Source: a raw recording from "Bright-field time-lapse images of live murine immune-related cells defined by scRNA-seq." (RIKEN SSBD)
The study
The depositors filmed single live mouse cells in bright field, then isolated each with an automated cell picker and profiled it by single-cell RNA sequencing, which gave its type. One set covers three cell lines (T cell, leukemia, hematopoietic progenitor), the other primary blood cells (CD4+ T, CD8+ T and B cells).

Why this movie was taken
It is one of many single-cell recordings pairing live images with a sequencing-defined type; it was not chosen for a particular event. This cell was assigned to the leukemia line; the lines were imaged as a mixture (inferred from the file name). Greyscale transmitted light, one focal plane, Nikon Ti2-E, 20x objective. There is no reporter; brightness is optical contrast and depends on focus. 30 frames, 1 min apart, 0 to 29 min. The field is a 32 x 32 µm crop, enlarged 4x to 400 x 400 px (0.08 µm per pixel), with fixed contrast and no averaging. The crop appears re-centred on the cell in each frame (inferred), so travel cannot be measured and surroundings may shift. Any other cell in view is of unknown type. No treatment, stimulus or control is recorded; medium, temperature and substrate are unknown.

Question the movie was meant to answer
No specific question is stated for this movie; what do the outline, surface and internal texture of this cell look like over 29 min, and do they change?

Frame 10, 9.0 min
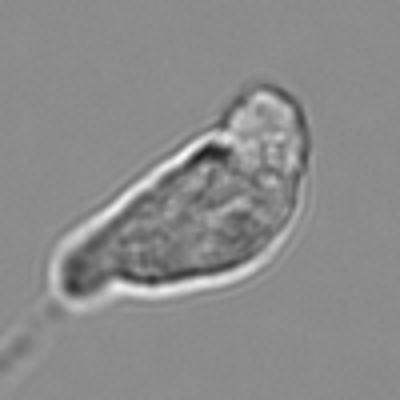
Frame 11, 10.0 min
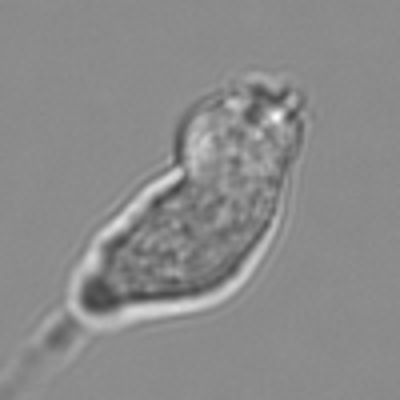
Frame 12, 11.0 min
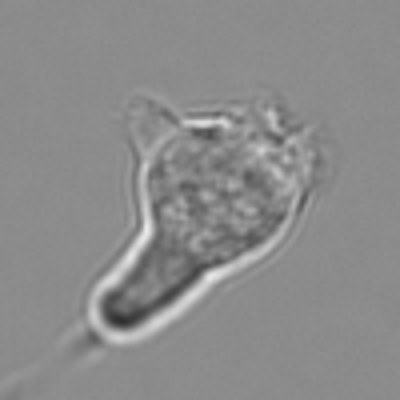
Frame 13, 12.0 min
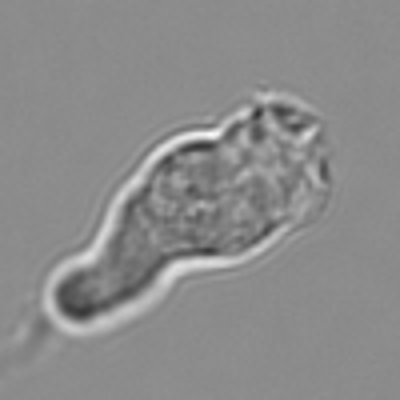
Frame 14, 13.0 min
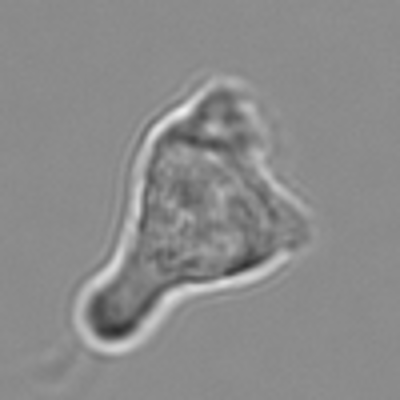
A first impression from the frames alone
A constriction appears to form near the front or mid-body and move rearward along the cell, in several rounds. The notes treat each notch or neck as a separate squeeze. Read in order, the border between wide body and narrower rear moves toward the tail. Its rough distance from the tail tip is 16-18 µm at 9 min, 12-14 at 10 min and 7 at 11 min. Later it is about 9-10 at 18 min and 7 at 19 min, then 10 at 22 min, 6-7 at 23 min and 4-5 at 24 min. The 14-15 min pair is also compatible. During 22-24 min the tail hardly moved, so that passage is not explained by the tail advancing through a fixed constriction. Constriction rings are known in crawling lymphocytes, often described as fixed on the substrate while the cell passes through. Movement relative to a stationary tail would instead suggest rearward cortical flow or a travelling contraction. With 1-min sampling, successive notches may not be the same structure.

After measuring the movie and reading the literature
A crawling leukemia cell's waist sometimes shifts backward
In one crawling mouse leukemia cell, the narrow waist clearly moved closer to the tail in two of four proposed episodes, only once on both sides with the tail still, and one picture a minute cannot show whether one waist travelled or new ones formed.

What decides the claim cannot be tested here: at one frame a minute there is no way to know whether successive notches are the same structure, and nothing labels actin, myosin or the nucleus.

This leukemia cell is an elongated crawler with a ruffling front and a dark uropod knob. The claim is that a waist forms forward and moves tailward in several rounds. Of four proposed rounds, two show a robust shortening and one of those is two-sided with a still tail. At 9-11 min an upper-flank notch lies about 15, 11 and 6 µm from the knob in all six outline settings, with no partner at 9-10 min, so it is not a ring. At 22-23 min both sides show it, 9-11 to 4 µm and 7-8 to 4-5 µm. At 18-19 min the upper neck appears in only 2 of 6 settings; 14-15 min is within error; at 24 min the lower notch is forward again.

The reader read tail stillness from a re-centred crop, which is not valid. The faint fixed background pattern gives a camera frame: 95 consistent links, with about 0.6-0.7 µm noise per step. There the tail moved 0.8 µm at 22-23 min while the upper notch moved 5-7 µm and the lower 2-3 µm rearward. If it is one neck, a substrate-fixed ring fails. But the front also came 3-4 µm closer to the tail, so backward settling of the wide body matches the lower shift and about half of the upper. At 10-11 min the whole cell slid back 5 µm; at 18-19 min the tail advanced 9 µm.

Notch order is not distinguishable from shuffled order (p=0.89 and 0.32; longest run p=0.06). A positive control shows this excludes a clean continuous travelling neck but has poor power if a third or more of the notches are unrelated. Two skew tests lean the reader's way. So occasional travelling necks remain possible, and the smooth 9-11 min run is the best evidence for them.

Could the data handling make it? Re-centring cannot change distances within the cell. Single-plane imaging can turn a raised lobe into an apparent border, and sparse sampling can make unrelated notches look like one moving. Enlargement from 0.32 µm pixels is too small an effect.

One of five other movies shows a weak one-sided sequence. The best reading is ordinary amoeboid remodelling. Rear-travelling shape waves are known in Dictyostelium (PMC3305346) and fly cells (PMC12148041), so at most this is one possible further case. No paper comes with the record.

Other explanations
1. Rear-travelling contraction or shape wave, or cortical flow carrying a notch (about 23%). For: 9-11 min upper flank (robust) and 22-23 min both flanks; implied about 3-7 µm/min; known in other amoeboid cells. Against: one-sided at 9-11; sides part at 24; no significant sequence; speed 5-10 times below the 35 µm/min reported in Dictyostelium, and waves that fast would be aliased here.
2. Ring fixed on the substrate with the cell passing through (about 5%). Against at 22-23: tail moved about 0.8 µm while the upper notch moved 5.1-6.7 µm. Not excluded if the 23 min neck is new. At 18-19 the tail advance is ample, but the lower notch moved about 4 µm forward in the camera frame, so a strictly fixed ring fits poorly.
3. Nuclear or organelle bulk shifting, neck at its rear edge (a version of the leading explanation). For: a round textured body lies ahead of the neck at 18-19 and 23 min. No nuclear label, so untested.
4. Focus or optical border (about 5%). For: inverted-contrast lobes at 9, 10, 18, 21, 22 min. Against: outline notches also exist there.

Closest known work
Nearest opened: PMC3305346 (passages), boundary-curvature waves in Dictyostelium. High-curvature regions start at the front and travel to the back on alternating sides; stationary to the substrate in adherent cells, about 35 µm/min in non-adherent cells, absent in non-adherent myosin II nulls. Same: one-sided rearward curvature features. Differs: amoeba, protruding bumps rather than necks, seconds-scale sampling. Left as new: only a possible instance in one mouse leukemia cell.
PMC12148041 (passages): Drosophila fat body cells swim by stochastic actomyosin waves going rearward, with cycles of elongation and rounding. Same: repeated rear-directed deformation. Differs: species, labelled actin. It cites lymphocyte swimming work (Aoun 2020) as showing rearward cortical flow with deformation a minor factor.
PMC3770602 (passages): lateral projections on Dictyostelium move rearward on the cell while stationary to the substrate. Same: rearward feature on the cell. Differs: fixed outside it.
PMC9763939 (passages): B-cell leukemia lines migrate with uropods; no travelling constriction in the passages returned.
PMC7499394 (Aoun 2020): not available in the open collection.
Memory lead only, untested: Haston and Shields 1984, 'Contraction waves in lymphocyte locomotion'; a search did not find it. If remembered correctly, it is the closest precedent and would leave little new.

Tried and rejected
- Maximum-gradient width along the body always picked the tail knob; 60% and 80% width thresholds were noisy and often hit the knob. Their lag-1 autocorrelation near 0 is weak evidence; skew tests there gave p=0.05 and p=0.02 in the 9-24 min window (small falls, larger jumps forward), which leans toward the reader's idea, but not clearly over 4-29 min (p=0.17, 0.40) and with several tests run.
- Retraction fibre left in the outline; notches behind the knob ignored.
- First registration, 30 px search, clipped two links; redone at 60 px with multi-lag consistency.
- Tail stillness cannot be read from crop coordinates; registration shows it held at 22-23 min.
- The first version relied on the shuffle test without a positive control; the control shows that it is strong only against a clean continuous wave and that its run-length part is uninformative at the relevant speeds.
- plate16_84 not quantified (cut off by the crop); internal texture not tracked.

